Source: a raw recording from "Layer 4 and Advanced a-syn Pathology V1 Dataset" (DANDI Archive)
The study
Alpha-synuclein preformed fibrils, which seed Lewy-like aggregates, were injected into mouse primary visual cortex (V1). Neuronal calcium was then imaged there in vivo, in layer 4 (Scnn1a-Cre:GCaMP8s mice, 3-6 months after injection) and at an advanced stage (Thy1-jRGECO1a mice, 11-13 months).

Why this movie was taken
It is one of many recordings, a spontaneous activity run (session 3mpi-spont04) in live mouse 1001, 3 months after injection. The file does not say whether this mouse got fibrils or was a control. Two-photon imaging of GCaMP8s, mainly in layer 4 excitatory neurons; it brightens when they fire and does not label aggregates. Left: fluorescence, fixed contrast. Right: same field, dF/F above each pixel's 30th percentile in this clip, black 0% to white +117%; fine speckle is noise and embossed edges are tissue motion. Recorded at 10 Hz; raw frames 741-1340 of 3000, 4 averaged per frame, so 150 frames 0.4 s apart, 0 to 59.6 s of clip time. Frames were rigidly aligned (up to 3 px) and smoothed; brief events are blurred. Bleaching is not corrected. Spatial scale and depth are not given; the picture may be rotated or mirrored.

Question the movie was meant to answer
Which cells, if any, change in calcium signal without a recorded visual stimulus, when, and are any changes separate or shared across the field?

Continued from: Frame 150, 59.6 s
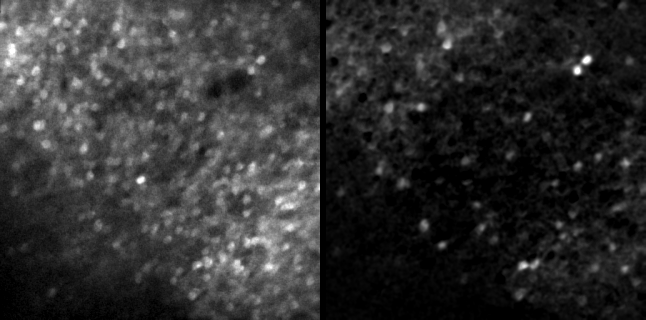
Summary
Layer 4 excitatory neurons receive thalamic input and excite one another; when they spike, calcium enters and GCaMP8s brightens. Over this minute without a recorded stimulus, the network alternated between near-silent lulls and irregular, partly shared bouts. Neuropil calcium, mostly from local axons and dendrites, was raised around 2.8–7.2, 24.8–25.6, 28.0–28.4, 30.4–32.8, 36.4–40.8 (with a dip near 38.8), 44.4, 52.4–54.0 and 56.8–59.6 s, with briefer pulses near 10.0, 47.6, 49.6 and 50.8 s. Rises at 14.0, 20.4, 42.4, 44.4, 55.6 and 58.4 s are less certain in size because the tissue also moved. Lulls fell near 15–17.6, 24, 27, 35, 43.5, 46, 50.4 and 54.5 s.

Each bout recruited a scattered minority of somata, and membership changed from bout to bout. Some cells rose before the haze, others as it faded, and several stayed raised for seconds, probably through repeated firing. The haze often vanished within 0.4 to 0.8 s while separate somata stayed bright. The movie ended with two close neurons beyond the vessels bursting at 59.2–59.6 s. Returning common drive plus cell-specific input could explain this pattern; neither was measured.

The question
The movie answers this partly. Many neurons do change without a recorded stimulus, and the changes are both shared and separate. Shared activity is clearest in the neuropil rises near 25, 28.4, 30.4 and 52.4 s, when the tissue held still. Separate activity is clearest at 28.8 s, when isolated somata stand out after the haze collapses, and in the pair at 59.2–59.6 s, which also brightens in raw signal. A strongly shared neuropil signal over weakly correlated cells was also found in layer 2/3 of mouse V1 (PMC5519560).

Focus changed in steps before 15 s, drifted from about 33 to 46 s and shifted again at 58 s, so some turnover of cells is a change of view, and 0.4 s averaging hides fine timing. Another spontaneous run of this mouse and one of a second mouse show similar alternation, so it is not peculiar to this clip. The movie cannot identify the drive, or any alpha-synuclein effect, because treatment is unknown.

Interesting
First, bouts can start regionally. At 36.0 s neuropil in one corner had risen by about a fifth when the far side had risen by less than a tenth, and the field evened out within 0.8 s while successive frames matched closely; at 44.4 s the haze was strongest among the densely labelled neurons. This could mean a travelling wave or a local initiation site. Confidence is moderate for 36.0 s and low for 44.4 s, when the tissue moved. Unaveraged, motion-corrected recordings could map onset delays across many bouts.

Second, some neighbours alternated or fired in sequence: touching cells exchanged activity near 47–50 s, and the late pair rose one step apart. Over the whole clip, however, haze-corrected correlations between cells were near zero at all distances, so neighbours were not generally coupled. Confidence is moderate for these timings and low for their cause; single-cell optogenetic stimulation would test local coupling.

Third, one central soma was the brightest in the raw signal for much of the movie, but dimmed by about a third when the plane shifted, near 5–6 and 38–39 s, and recovered with it. Its long "raised" periods may therefore be focus rather than firing. It may hold more indicator, have raised resting calcium or be unhealthy. Confidence is high for the link to focus and low for the cause of its brightness. Calcium-insensitive imaging, nuclear filling and post hoc phospho-synuclein staining could separate these.

